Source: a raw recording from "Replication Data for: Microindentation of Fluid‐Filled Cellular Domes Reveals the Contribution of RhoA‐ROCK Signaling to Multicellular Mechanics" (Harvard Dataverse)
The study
The authors indent fluid-filled domes, places where a cultured cell monolayer lifts off the dish, with a micro-tensiometer to test the role of RhoA-ROCK signalling in multicellular mechanics. The cell type is not stated; a lab sheet suggests iPSC-derived choroid-plexus-like epithelium (inferred).

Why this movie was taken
It belongs to a permeability assay with 4 kDa dextran. Nine fields were each recorded twice at '0hr' and twice at '2hr' of Rho activation, with no untreated time-matched control. This is field 5, first recording, before activation. Live monolayer, top view. Grey is 488 nm-excited fluorescence, inferred to be dextran; darker areas then have less dye in the optical section. Cells have no recorded label, domes are not annotated, and the bright specks are unidentified. One confocal plane, 4x/0.2 NA, 3.04 µm per pixel, field 3.1 mm wide; 8 frames, 78 s apart, 0 to 547 s. No stimulus is recorded during the movie; when dextran and drug were added is not recorded. Contrast is fixed, set per movie, with the brightest specks clipped, so brightness cannot be compared between movies. A weak 561 nm channel is omitted. The recording was not chosen for what it shows and may be uneventful.

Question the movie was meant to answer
Before Rho activation, how is the dextran signal distributed across the field, and does it change over about 9 min?

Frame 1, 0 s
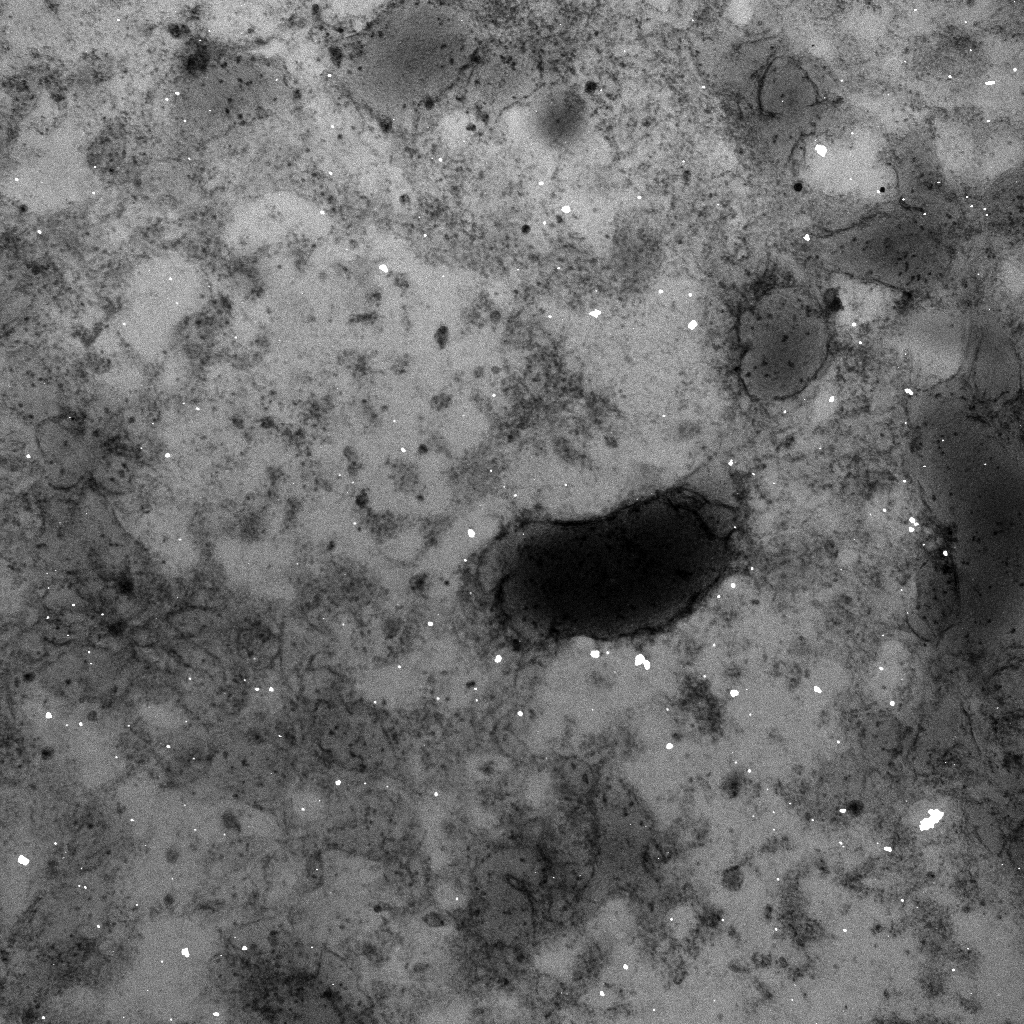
The culture is probably a choroid-plexus-like epithelium, a sheet sealed by tight junctions. Domes form in cultured epithelia when cells pump ions and water from their apical toward their basal side, so fluid collects under the sheet and lifts it, while stretched cells and their actomyosin balance the pressure [PMC10690596]. Choroid plexus normally secretes the other way, driven by apical sodium pumps and across relatively leaky junctions [PMC5508927], so domes here would need net transport toward the dish by some route, perhaps altered polarity; the movie does not report it. RhoA, through ROCK, raises myosin contractility, which can stiffen the dome wall but can also strain junctions. The 4 kDa dextran is small enough to report paracellular leak, and this recording provides the state before Rho activation.

The sheet is already uneven in how it excludes dye. One elongated compartment, roughly 0.8 mm long, shows only about a tenth of the field's typical signal in its core and has a sharp, dark, partly folded margin, as expected if a dome's cell wall separates its fluid from the dyed medium. A second dark region at the field's edge keeps about a third, and several smaller outlined areas are intermediate. Those may be leakier domes, or shallow ones that only partly fill this thick optical section; one frame cannot separate the two. Elsewhere dextran is widespread, mottled by dark patches that are probably cells or debris displacing dye. The bright specks may be dye aggregates or labelled debris.

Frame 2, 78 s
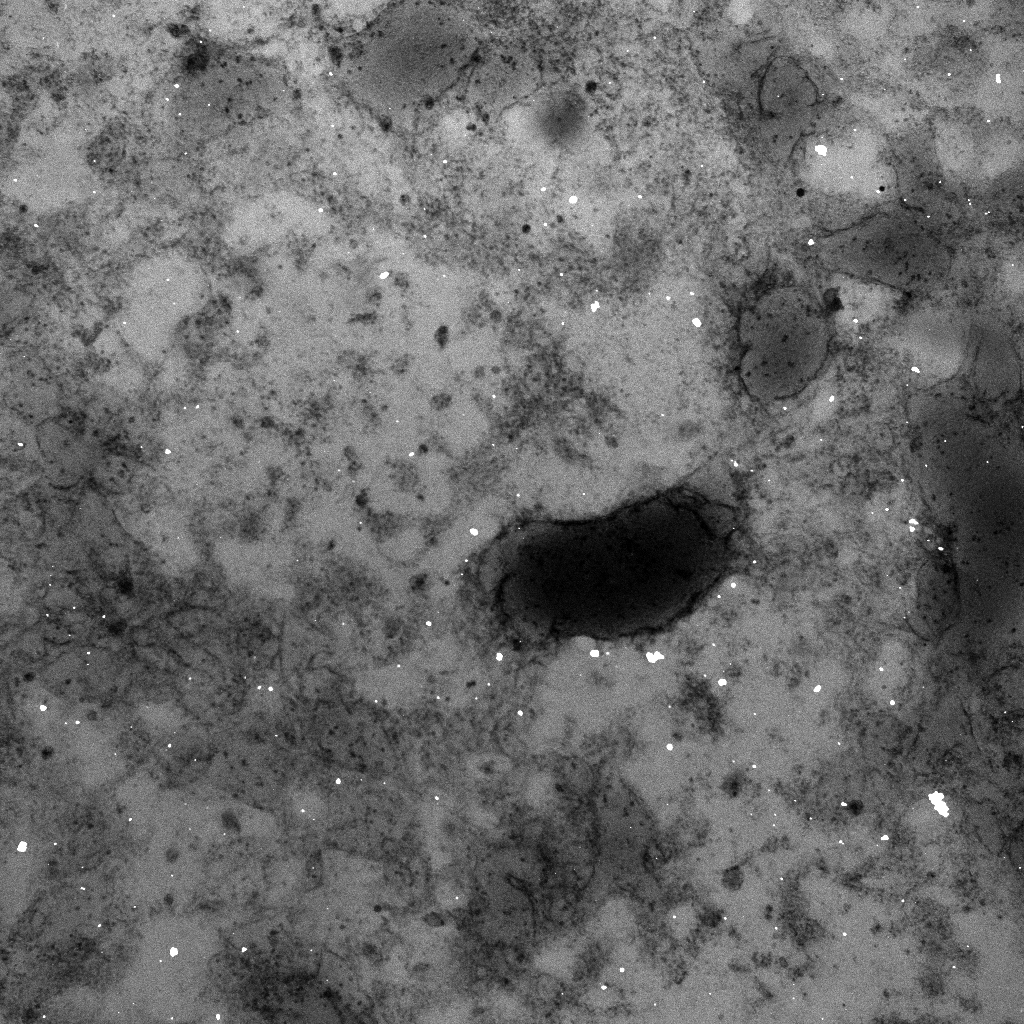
The cell sheet holds its barrier over this interval: the elongated dark compartment keeps its low dextran and sharp, folded margin, and the shallower rounded areas also hold their shape and shade. Free 4 kDa dextran should diffuse on the order of 100 µm in 78 s, so an open edge would have blurred visibly. Something is holding the dye back, probably the sealed cell wall of a dome, though a dense cell mass that displaces dye would look equally stable.

The visible motion is in the bright particles. The largest turns and shifts about 50 µm, and others drift in differing directions, while many stay put. Those that moved are evidently not firmly anchored to cells, and the largest is too big for Brownian motion to carry that far. Local fluid flow is likely, from convection, stage movement or, more speculatively, beating cilia. The pale patch beneath the largest stays behind, so it is probably a dye-filled gap among the cells.

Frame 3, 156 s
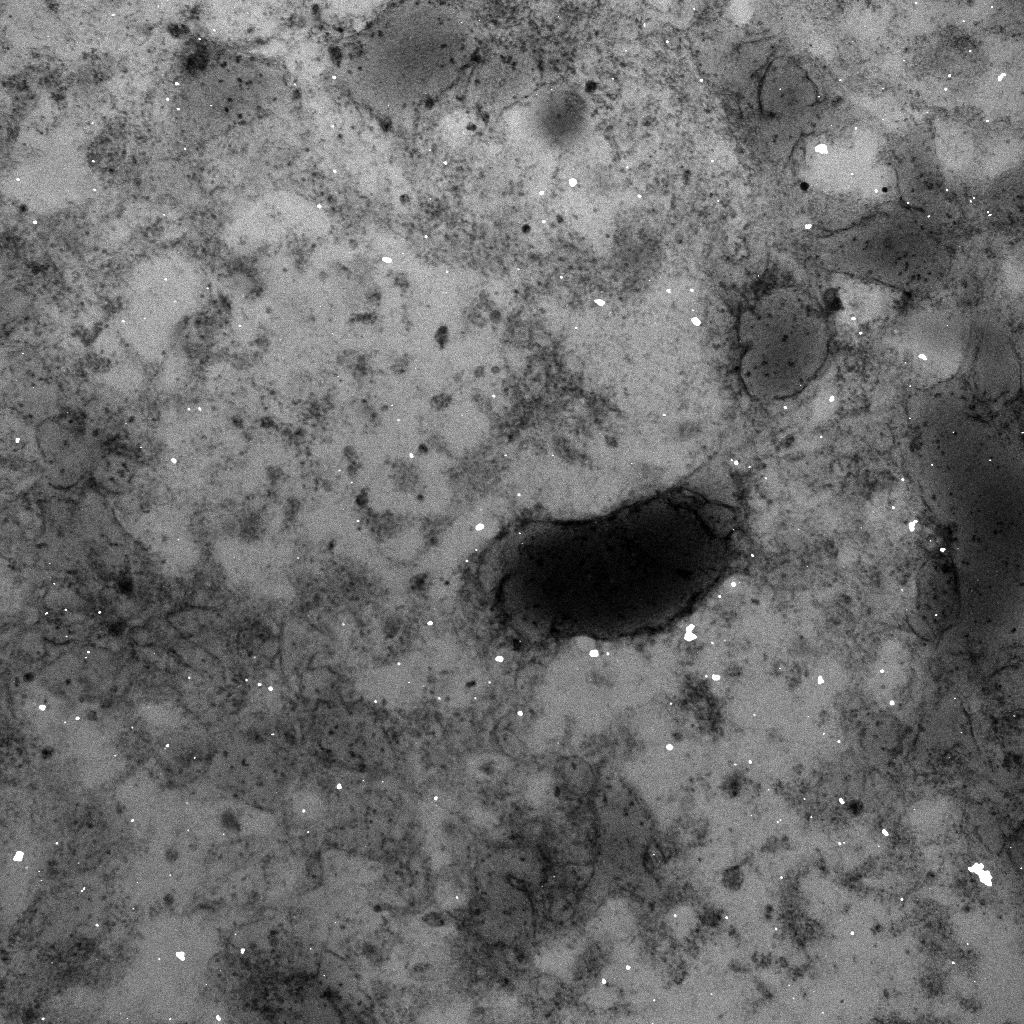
The cell sheet keeps excluding dextran while the bright clumps around it move faster. The elongated compartment and the edge region stay as dark as before, and their folds and outlines do not shift, so no leak is visible over these 78 s.

The largest clump travels about 250 µm, roughly five times its previous step and about 3 µm/s, whereas Brownian motion would carry something that size only a micrometre or two. A second clump turns and slides about 130 µm along the outside of the compartment's margin without crossing it, as expected if the fluid carrying it skirts a raised wall. The two head in different directions while cells and many specks stay put, so this is not image drift but probably local flow, source unknown.

If that flow stirs the medium, the dark compartment is unlikely to be a stagnant, dye-poor pocket open to the bath. A sealed dome still fits best, though a dense cell mass remains possible.

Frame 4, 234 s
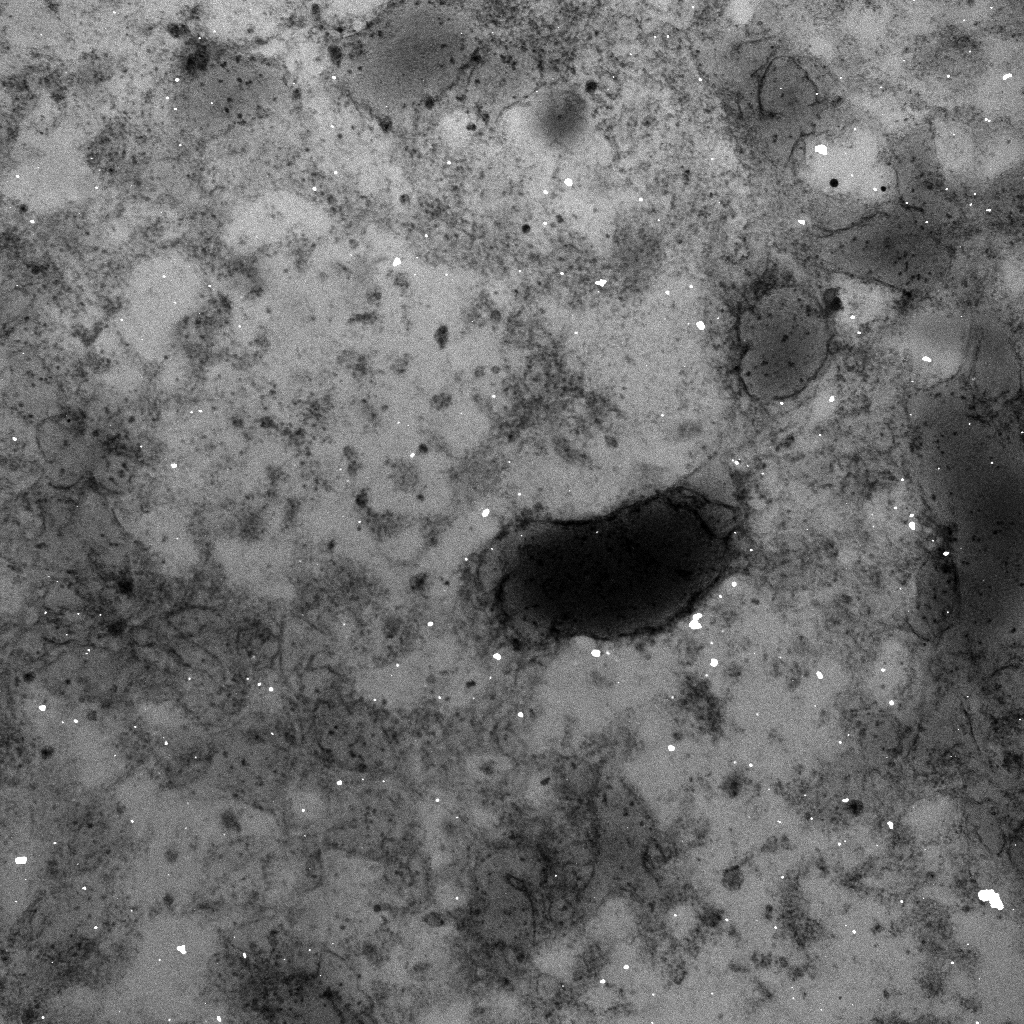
The dye-poor regions stay dye-poor for another 78 s. The elongated compartment keeps its low signal with its folds in the same places, and the shallower outlined areas do not fill, so there is no visible sign of a leak or of a dome collapsing.

The two big clumps slow, though not all loose material does. The largest goes about 80 µm, a third of its last step, and the clump beside the compartment about 40 µm, ending against the outer margin without crossing it, on strongly diverging courses. Some small specks still travel 45 to 60 µm, so each clump may simply have met slower water or touched the cells, and the flow as a whole need not have weakened.

A small bright speck now appears over the dark compartment, just inside its margin. It may be resting on a dome's roof or floating in the bath above it; nothing here shows that it passed through the wall.

A small, dark, round body also makes its largest move so far, about 90 µm onto a dye-rich patch. It excludes dextran but is not anchored, so it is probably a shed cell or debris. Some of the dark spots, then, are loose bodies rather than part of the sheet.

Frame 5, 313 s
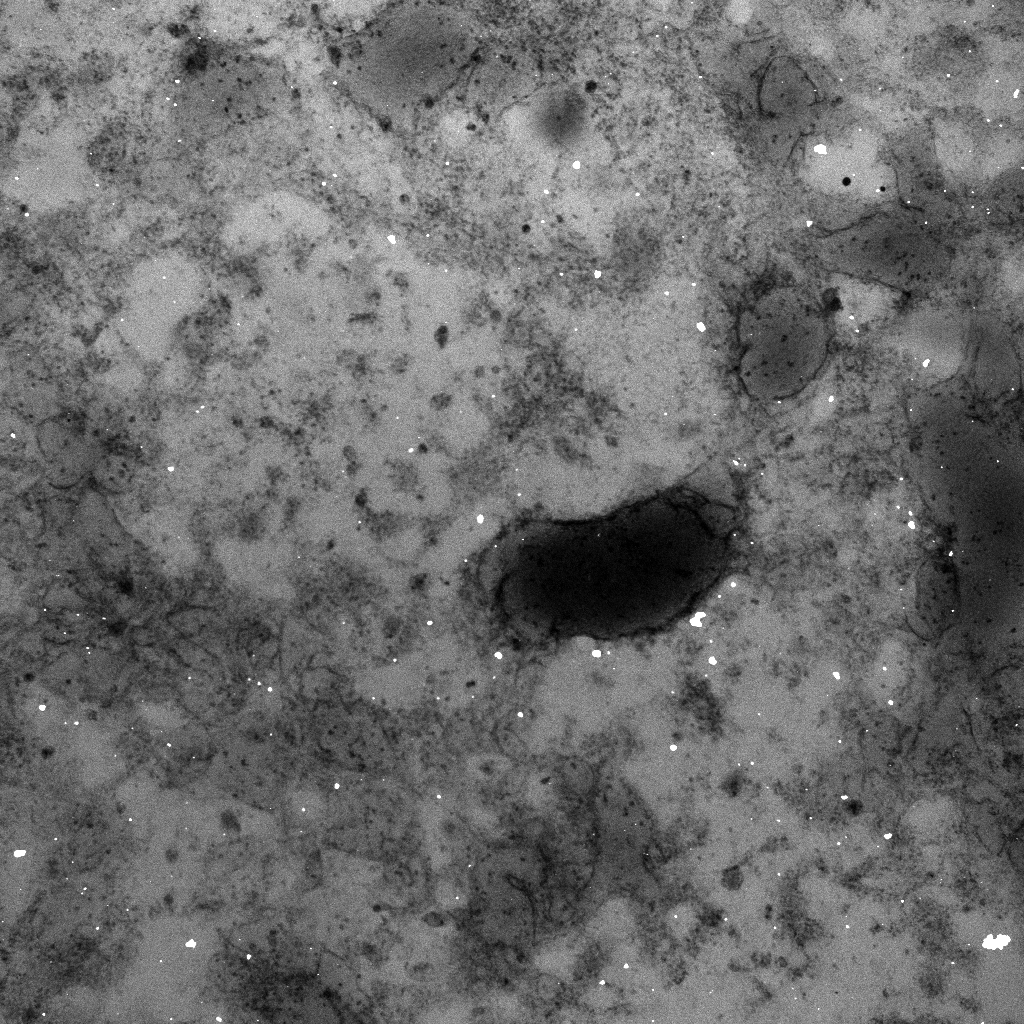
The dye-poor regions still hold after about five minutes. The elongated compartment keeps its low dextran and its folds, and neither the edge region nor the outlined rounded areas fill or change shape. In this time free 4 kDa dextran should diffuse roughly 200 to 300 µm, more than the compartment's half-width of about 200 µm, so an open pocket should have filled noticeably to its centre. A very slow leak could still go unseen.

The loose material still does not move in step. The largest clump turns and speeds up again, covering about 130 µm, while the clump at the compartment's margin shifts less than 10 µm and has probably lodged against the cells there. Smaller specks drift up to 70 µm in various directions, more of them against the largest clump's course than with it. Local, fluctuating flow fits, source unknown. The small speck over the compartment barely moves. The dark round body slides another 40 µm or so, supporting a loose cell or debris.

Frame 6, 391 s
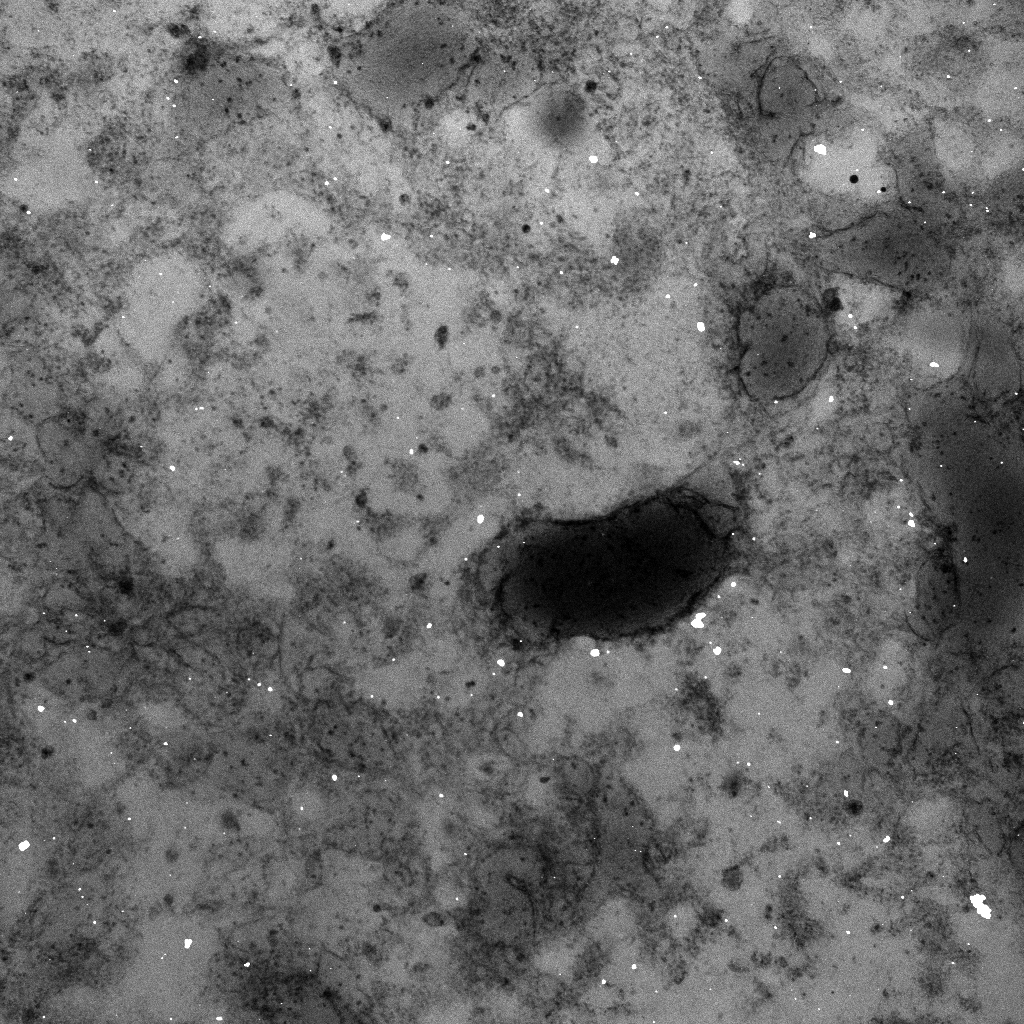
The dye-poor regions are unchanged over this interval, with the elongated compartment still low in dextran and its folds in place, and the edge region and outlined rounded areas keeping their shade and shape. The shallower areas are therefore not visibly filling either, which argues against rapid leak as the cause of their intermediate signal, though it does not rule out areas that equilibrated before recording began.

A bright speck crosses the dark, folded margin of the edge region, moving about 50 µm to lie over its dye-poor side. A particle this size would not slip between sealed cells, so it probably went over the top. If so, medium lies above this region, and dye in that layer could supply part of its intermediate signal.

Fluid above the cells probably still carries the loose material, but not as one current. The largest clump turns again and travels about 120 µm, close to its previous pace, while free specks move 20 to 65 µm, about as many against its direction as with it.

The clump at the compartment's margin moves no more than about 5 µm, which strengthens the reading that it has lodged against the cells. The dark round body slides about 25 µm, continuing its slowdown.

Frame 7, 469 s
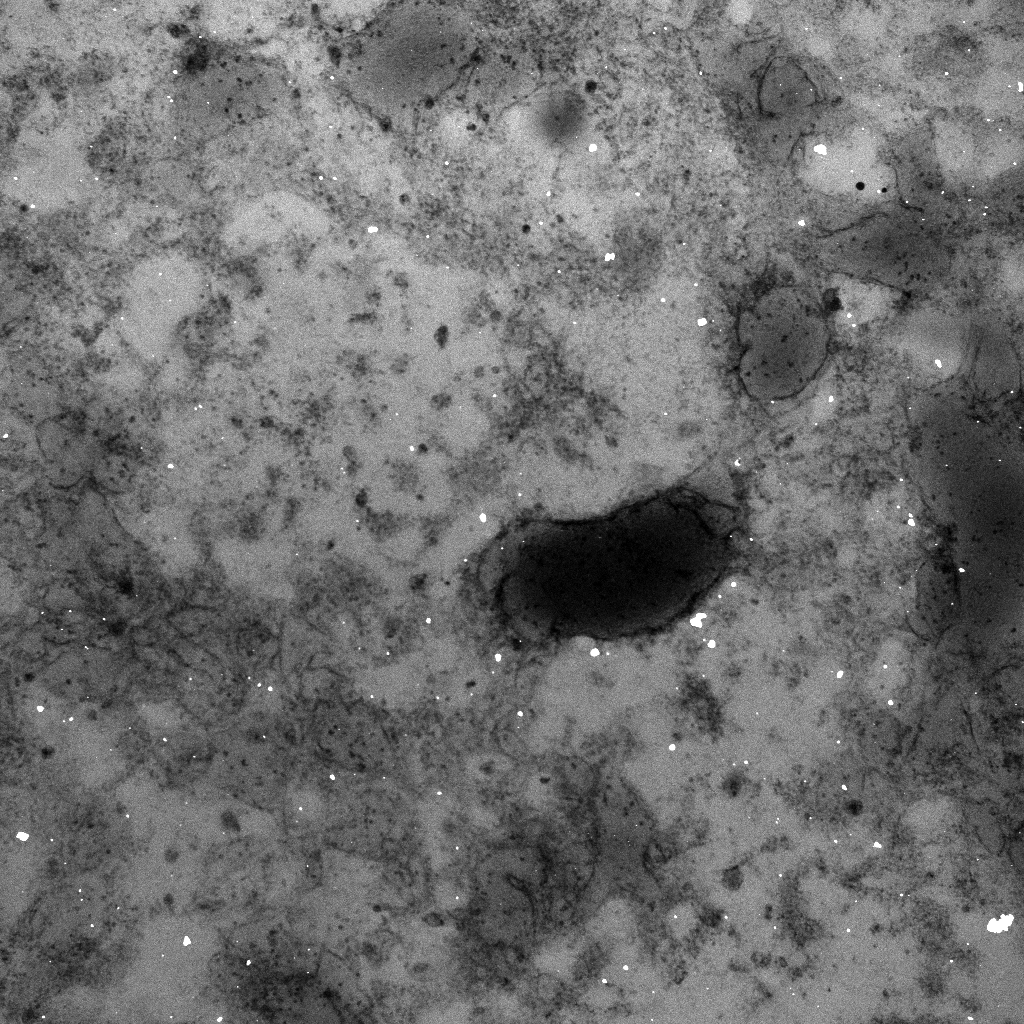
The dye-poor regions still hold close to eight minutes in: the elongated compartment keeps its low dextran and its folds, and the edge region and the outlined rounded areas neither fill nor change outline. If the compartment is a dome, its junctions are not leaking visibly, and its wall shows no lateral collapse or contraction before Rho activation.

The fluid probably moves most of the small material together in this interval, with the largest clump as the exception. The clump turns roughly a quarter of the way round and travels about 80 µm, while about four in five of the moving specks, far apart across the field, drift 15 to 50 µm in broadly the opposite direction. That is the most coherent drift so far, as expected if a broad current carries the specks while the clump sits in another layer. Convection could produce such opposing flows at different heights, all seen within this thick optical section, but the height of each particle is not known.

The clump at the compartment's margin does not move, so it still appears lodged. The dark round body slides about 30 µm, roughly in the largest clump's direction, so its slowdown has not continued and it remains unanchored.

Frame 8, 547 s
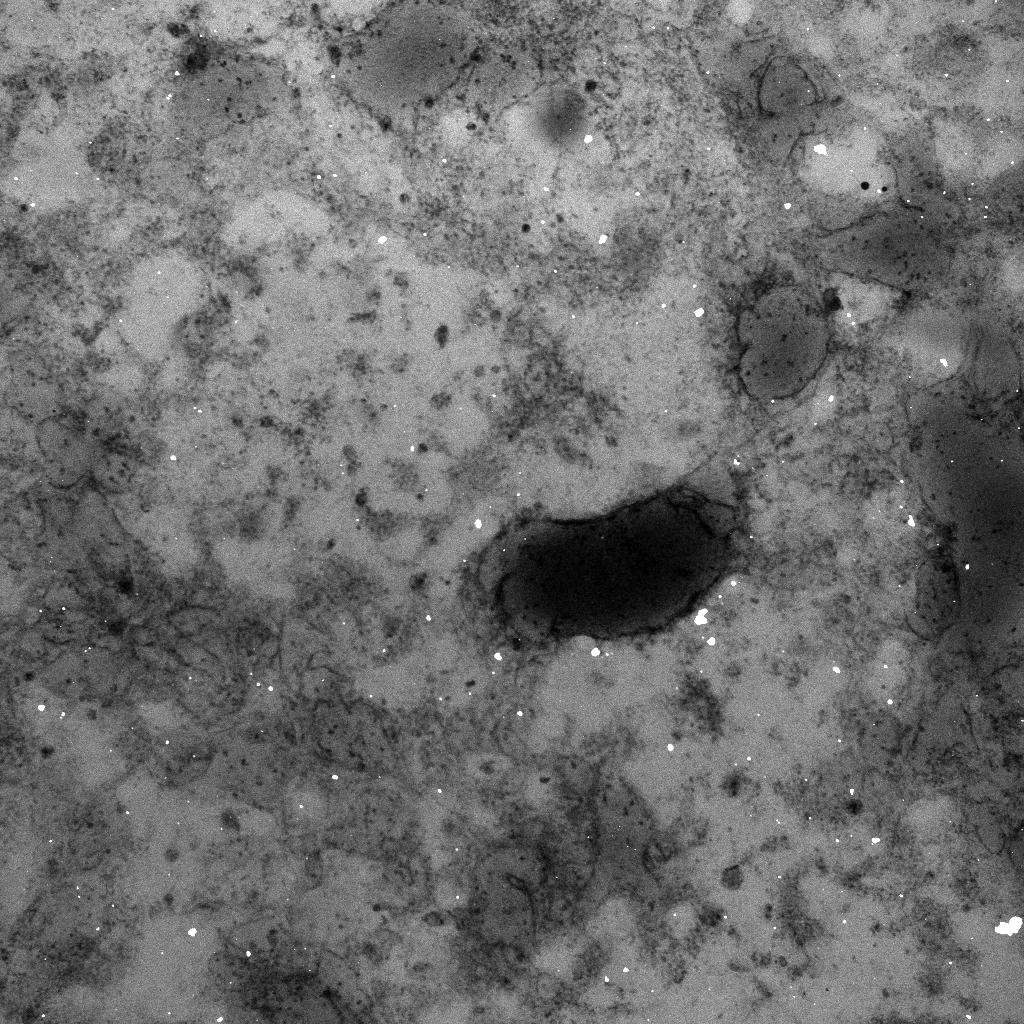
The compartment still excludes dextran at the end of the recording, with its low signal and folds essentially unchanged, and neither the edge region nor the rounded areas fill. Over nine minutes free 4 kDa dextran should diffuse roughly 300 to 400 µm, so a freely open pocket should have filled. Instead the signal in these regions has risen by only about 1 to 2% of the field's typical level since the start, too little and too widely shared to separate a slow leak from instrument drift. The baseline distribution before Rho activation is therefore patchy but stable, most simply explained by sealed domes. This tests only the walls around the dye-poor regions, not the whole sheet, and slow leakage or a dense cell mass remains possible.

Fluid probably still moves the loose material, unevenly. The largest clump slows to about 30 µm, while several specks move 30 to 65 µm. Their directions still differ, but over the whole recording most of the mobile specks have crept the same way, opposite to the largest clump's overall path, so a slow broad drift probably underlies the fluctuations. The clump at the compartment's margin turns and shifts about 13 µm, so it is caught loosely there, not fixed. The dark round body slides another 15 µm, still unanchored.

